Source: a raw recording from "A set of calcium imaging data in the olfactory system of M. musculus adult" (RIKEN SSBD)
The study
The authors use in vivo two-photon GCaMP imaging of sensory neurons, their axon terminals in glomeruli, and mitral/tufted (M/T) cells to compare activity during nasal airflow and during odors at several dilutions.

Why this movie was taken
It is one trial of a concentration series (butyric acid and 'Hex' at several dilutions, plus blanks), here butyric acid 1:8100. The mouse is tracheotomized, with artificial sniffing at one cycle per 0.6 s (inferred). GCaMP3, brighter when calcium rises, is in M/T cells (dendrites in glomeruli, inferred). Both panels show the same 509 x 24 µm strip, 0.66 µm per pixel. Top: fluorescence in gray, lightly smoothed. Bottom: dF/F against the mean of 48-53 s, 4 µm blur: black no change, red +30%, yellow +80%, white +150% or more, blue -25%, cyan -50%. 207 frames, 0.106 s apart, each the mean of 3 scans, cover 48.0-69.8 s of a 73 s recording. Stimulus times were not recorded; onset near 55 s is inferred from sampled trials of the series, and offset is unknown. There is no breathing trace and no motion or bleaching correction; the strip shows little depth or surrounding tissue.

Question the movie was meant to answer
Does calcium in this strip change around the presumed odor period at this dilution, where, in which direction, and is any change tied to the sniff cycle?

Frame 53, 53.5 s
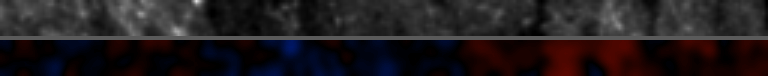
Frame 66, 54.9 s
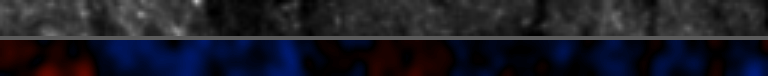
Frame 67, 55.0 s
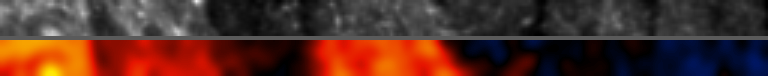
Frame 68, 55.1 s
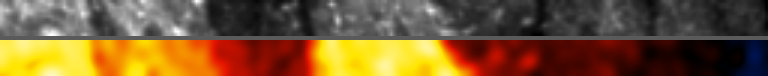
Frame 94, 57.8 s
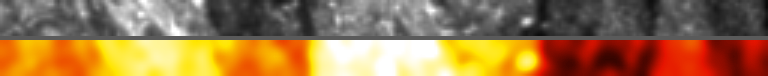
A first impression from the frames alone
Sniff timing before the odor may predict the order in which glomerular territories join the odor response. Frames show: at 50.8 s and 54.9 s, while the branching processes are in their trough, the middle territory is slightly above the mean, and at 54.9 s the tufts beyond the branches are too. One frame later these two territories rise most strongly. The branches follow, then the adjoining processes, the narrow far territory and, about 1.4 s after onset, the outermost tufts. Before the odor, the far tissue and far tufts also peak about 0.1 s after the branches. Established: airflow and odor can both drive sensory neurons, and glomeruli differ in latency. Inference: a latency fixed for each glomerulus, such as epithelial position along the airflow path or circuit delay, may set both orders. If so, odor latency would partly report anatomy rather than only receptor affinity. The middle territory's phase before the odor rests on swings of 1-4%, and frame 66 may already contain the start of the odor response.

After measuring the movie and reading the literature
Sniff timing does not predict odor recruitment order
Different patches of a mouse's smell-processing brain tissue rise and fall at slightly different moments of each odorless sniff, but that timing did not tell which patch would respond first to an odor: the weak match seen in this one recording was absent or reversed in all three other odor recordings of the same strip.

What could not be tested comes first: no odor and dilution was repeated, there is no airflow or valve record, and all trials come from one strip in one animal.

Before any odor, this strip of mitral/tufted tissue already pulses with the artificial sniff, every 0.597 s, and its territories do not pulse together. The middle territory and adjoining processes peak about 0.1 s before the bright branches; the far tissue, narrow far territory and outermost tufts peak 0.05-0.1 s after them. The map is close to this in 8 of 8 territories in Hex 1:100, 6 of 8 in Hex 1:2700 and the blank, but 2 of 8 in butyric acid 1:100, so it is not rigidly fixed. The recruitment order for butyric acid 1:8100 is also real: left tufts and middle first, the adjoining processes and narrow far territory late, the outermost tufts 1.3 s behind.

The step from one to the other fails. In this movie the orders correlate at 0.3-0.7 depending on the measure, over nine territories, and lose significance without the outermost territory. The adjoining processes are early in the sniff and late to the odor. Frame 66, on which the first reader relied, already contains the rise in left tufts, middle and branches.

A positive link appears in 1 of 4 odor trials; it is about zero in butyric acid 1:100 and negative in both Hex trials, with a pooled mean of -0.20 or -0.07. Between butyric acid 1:8100 and Hex 1:100 the phases match within 34 ms, yet 4 of 7 excited territories (20% of peak) or 5 of 7 (50%) change latency beyond noise, and the left tufts switch to suppression. A strong link would have been seen (implanted rho 0.88); a weak one would not.

Why the order differs is inferred. Stronger drive may bring earlier responses: that holds here by two of three measures, but not significantly in the three other trials or in column bins. Published work already reports dynamics specific to glomerulus and odorant (PMC8059884). The probable source paper could not be read.

Processing: each 0.106 s frame averages three scans of the whole strip, which blurs timing but equally for all territories; phase errors are 3-22 ms and the latency changes exceed 100 ms. Display gamma was inverted, but rounding and the unsubtracted detector offset can alter percent changes, mostly in dark territories C and D. Drift and saturation are negligible. The 24 um strip may mix cells and neuropil. The 21.8 s excerpt limits baseline to about 11 cycles.

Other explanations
1) A latency fixed per glomerulus (epithelial position or circuit delay) is the main cause of both orders. For: rho 0.3-0.7 in this movie. Against: no positive link in 3 of 3 other odor trials, and order changes at a constant phase map. About 3%.
2) A weak shared delay hidden under larger odor-specific differences. For: scatter of 300 ms would hide it. Against: mean rho is slightly negative. About 10%.
3) The trial-to-trial change of order reflects delivery or brain state, not odor. Cannot be excluded without repeats; but a phase-fixed order would still be contradicted. Odor onset falls at 0.48-0.70 cycle after the branch peak in the four trials, a difference of up to about 0.13 s that is common to all territories.
4) Contributor to what was seen, not a full rival: frame 66 already holds the start of the response (z about 3 in A, E and B), and one late, weak territory (I) carries much of the correlation.
5) Processing artefact: see the full report; does not explain the order. Mixed neuropil signals in weakly modulated E and I are not excluded.

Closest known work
Nearest opened: PMC8059884 (passages read): glutamate on M/T dendrites; one glomerulus shows different inhalation-linked dynamics for different odorants, and it describes sensory input latency as glomerulus- and odorant-specific. Same: timing depends on the odor as well as the glomerulus. Differs: glutamate, no test against phase in odorless air. Left as new: only the small negative test of clean-air phase against odor order.
PMC6397951 (passages read): onset latency spreads over about 150 ms and is shared within a glomerulus. Differs: juxtaglomerular cells, no calcium regularly coupled to respiration before the odor.
PMC6597857 (passages read): artificial inhalation; clean-air responses in 22 of 231 superficial tufted and 0 of 89 mitral cells, too rare to compare latencies.
Iwata et al. 2017 Neuron: not opened, lead only.

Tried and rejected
Latency at 4 SD, 20% and 50% of peak with the fitted rhythm subtracted; 20%, 50% and steepest slope without subtraction, with and without the outermost territory (without I the other trials run from -0.86 to -0.01); blank-trial phase as predictor (0.18 to 0.55 in this movie, 0.07 to 0.22 in Bua 1:100, -0.38 to -0.69 in Hex 1:100); 16-px columns (phase against latency at 20%/50%: 0.26/0.42 here, -0.22/-0.46, -0.36/-0.16, -0.54/-0.52 elsewhere); implanted positive control; noise resampling, pooled permutation and power for weak links. One script crashed on a suppressed territory and was rerun. With this many measures no single p value should be leaned on: the one p<0.05 for the claim (0.68, p 0.04) and the one p 0.01 for the reverse (-0.86) are both unreliable. Territory A is excluded from latency tests in Hex trials because it is suppressed.

